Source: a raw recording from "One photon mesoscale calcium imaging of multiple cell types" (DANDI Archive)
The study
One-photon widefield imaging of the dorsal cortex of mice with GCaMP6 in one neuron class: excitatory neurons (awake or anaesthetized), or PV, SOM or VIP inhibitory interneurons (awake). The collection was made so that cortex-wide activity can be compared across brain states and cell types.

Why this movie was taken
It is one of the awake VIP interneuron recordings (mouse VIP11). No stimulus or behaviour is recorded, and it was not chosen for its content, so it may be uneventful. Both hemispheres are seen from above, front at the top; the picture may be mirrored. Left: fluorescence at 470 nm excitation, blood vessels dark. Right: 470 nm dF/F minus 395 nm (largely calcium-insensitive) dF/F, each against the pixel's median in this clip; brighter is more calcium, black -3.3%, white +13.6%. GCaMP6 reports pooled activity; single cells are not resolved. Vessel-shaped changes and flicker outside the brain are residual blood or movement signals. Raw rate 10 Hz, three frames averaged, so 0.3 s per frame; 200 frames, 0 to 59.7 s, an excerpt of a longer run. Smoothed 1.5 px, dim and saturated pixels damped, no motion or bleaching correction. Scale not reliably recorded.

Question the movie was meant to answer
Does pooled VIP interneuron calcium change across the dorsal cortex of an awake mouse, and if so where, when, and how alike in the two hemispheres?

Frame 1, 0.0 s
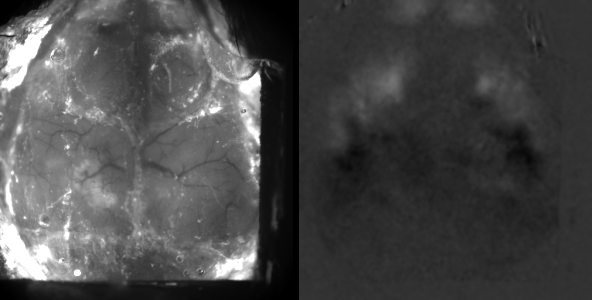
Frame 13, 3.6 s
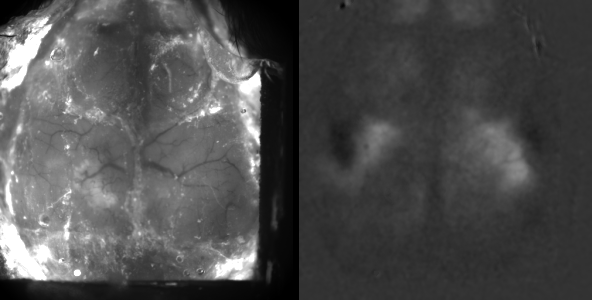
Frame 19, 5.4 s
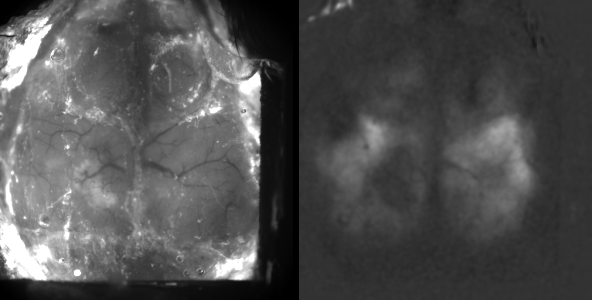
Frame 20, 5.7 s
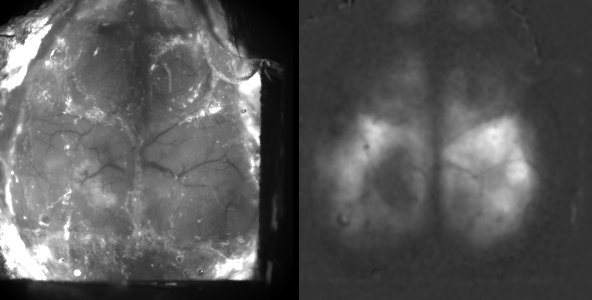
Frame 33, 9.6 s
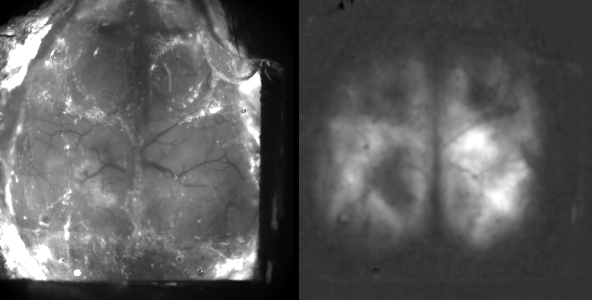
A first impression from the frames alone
The same frontal VIP opening sequence recurs about 51 s apart but ends once in a posterior surge and once in a deep low. Seen: at 0.0 s and again at 51.0-51.3 s, an oblique frontolateral rise sits in front of paired lateral parietal dips. Each time the medial frontal territories then light up on both sides (0.6-1.5 s; 51.9-52.8 s). After the first burst, parietal and then all posterior cortex is recruited (3.3-5.7 s) and stays active for about 20 s. After the second, posterior cortex stays flat and the frontal and lateral dips deepen. A weaker burst at 33.0 s is followed only by a brief partial parietal recovery. Inference: frontal VIP recruitment is not sufficient, and a hidden permissive state (cholinergic or noradrenergic tone, locomotion, or recent activity history) may decide whether it reaches posterior cortex. With so few cases, coincidence is a serious alternative.

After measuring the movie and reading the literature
Posterior VIP surges come with movement, in two mice
In an awake mouse, two similar bursts of VIP interneuron calcium at the front of the cortex ended differently; the one followed by a 20-second activation at the back was also followed by visible movement at the edge of the picture, and the other was not.

VIP interneurons are inhibitory cells known to become active when a mouse moves or is aroused. The first reader saw two similar bursts of frontal VIP calcium, 51 s apart, with opposite endings, and proposed that a hidden state decides whether frontal activity reaches the back of the cortex. No behaviour was recorded and nothing was manipulated, so that cause cannot be tested here.

The bursts are real. Medial frontal cortex rises on both sides to 4.0-5.5% at about 1 s and to 3% at 52.5 s, also before reference subtraction. After the first, parietal then posterior cortex stays active for about 20 s; after the second, posterior cortex does not rise. The two are each other's best spatial match, but shuffling frames barely lowers it (0.667 against 0.636), and the clip opens inside the first burst, so "the same sequence" is too strong.

Hair or tissue at the picture edge is still during the first burst, shifts at 3.6 s as posterior activity rises and jerks at 5.4 s, one frame before the posterior step. Around and after the second burst it does not move. The brain image does not shift.

In the VIP mice, 2 of 2 sustained posterior surges (VIP11, VIP14) came with edge movement; VIP15 had movement and only a small rise. A posterior rise followed 4 of 5 frontal peaks with later movement and 3 of 21 without. Burst size predicted nothing. This rests on few bouts: without four large-movement peaks the correlation vanishes (rho 0.08, n 22), 2 of 7 bouts were followed by a posterior fall, and an awake excitatory-neuron mouse had a surge with no edge movement. VIP15's largest burst coincides with movement, so bursts are not shown to be independent of it.

Processing sets limits. Three-frame averaging hides order below 0.3 s, the clip median makes lows relative, and the excerpt cuts off the first burst's onset and the end of VIP14's surge. These cannot make the burst or surge, but do weaken the order and "deep low" claims.

I infer that sustained posterior VIP activation accompanies movement or arousal, as documented for V1 VIP cells (PMC5030095), and that a frontal burst alone is not enough. The reader is right on that. Gating of spread, or a cholinergic role, is untested; parietal activity starts about 1.5 s before visible movement, so arousal or preparation may come first. Full runs with running and pupil records would decide it.

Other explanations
1. Hidden permissive state gates backward spread of a frontal burst (the reader's view), about 0.15. For: parietal activity in VIP11 begins before visible movement; VIP15 shows front then lateral/posterior; undetrended frontal level leads posterior level in circular-shift tests, except marginally in VIP11 (p 0.05), though one or two surges per clip make these weak. Against: burst size does not predict posterior change; rises after bursts do not exceed the shift null. State may matter; gating of spread is not shown. Prior posterior level is similar in the two cases: -0.6% and -0.7%.
2. Coincidence: one surge in this clip happens to follow one burst and one movement, about 0.15. The weak pooled statistics leave it open.
3. Frontal burst is movement preparation that sometimes leads to movement; compatible with the main account. For: bursts precede movement in VIP11 and begin before it in VIP15 (frame 48 vs 53), and M2 is linked to self-initiated walking (PMC10120783). Against: 20 of 26 frontal peaks have no edge movement within about 1.5 s.
4. Blood, motion or display artefact, below 0.05: 395 nm residual is about 1-2% against signals of 3-10% in 470 nm itself; no image shift; no repeated frames.

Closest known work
Nearest opened: PMC5030095 (passages): most V1 VIP neurons respond to locomotion (85% in darkness, 79% with stimuli). Same: posterior VIP activity rises with movement. Differs: single cells in V1, measured running, no frontal bursts. Left as new: only that brief bilateral frontal VIP bursts can occur without a posterior surge.
PMC9683790 (passages opened): VIP cells recruited across dorsal cortex by reward and punishment, with arousal and locomotion contributing. Differs: task events, one or two areas per mouse.
PMC10120783 (passages opened): widefield imaging of spontaneous and motorised locomotion; widespread activation at start. Differs: passages read do not concern VIP cells.
PMC10238096 (passages opened): cholinergic and noradrenergic axons track facial movement and walking; a plausible driver, not measured here.
PMC5946730 (not opened; search summary only): locomotion activates Vip cells in darkness.

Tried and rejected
Order test of the motif: order adds little. Frontal burst size as predictor of posterior change: none in any VIP movie (p 0.74-0.93). Prior posterior level as what separates bursts 1 and 2: equal. Top-right edge motion and right border as markers: weak, r 0.16-0.19. Circular-shift tests of movement against posterior level gave low p in VIP movies and SLC13 but not SOM14 (p 0.087); little weight given one or two bouts per clip. Removing the four strongest movement peaks abolished the pooled correlation. A last search was refused at the limit.

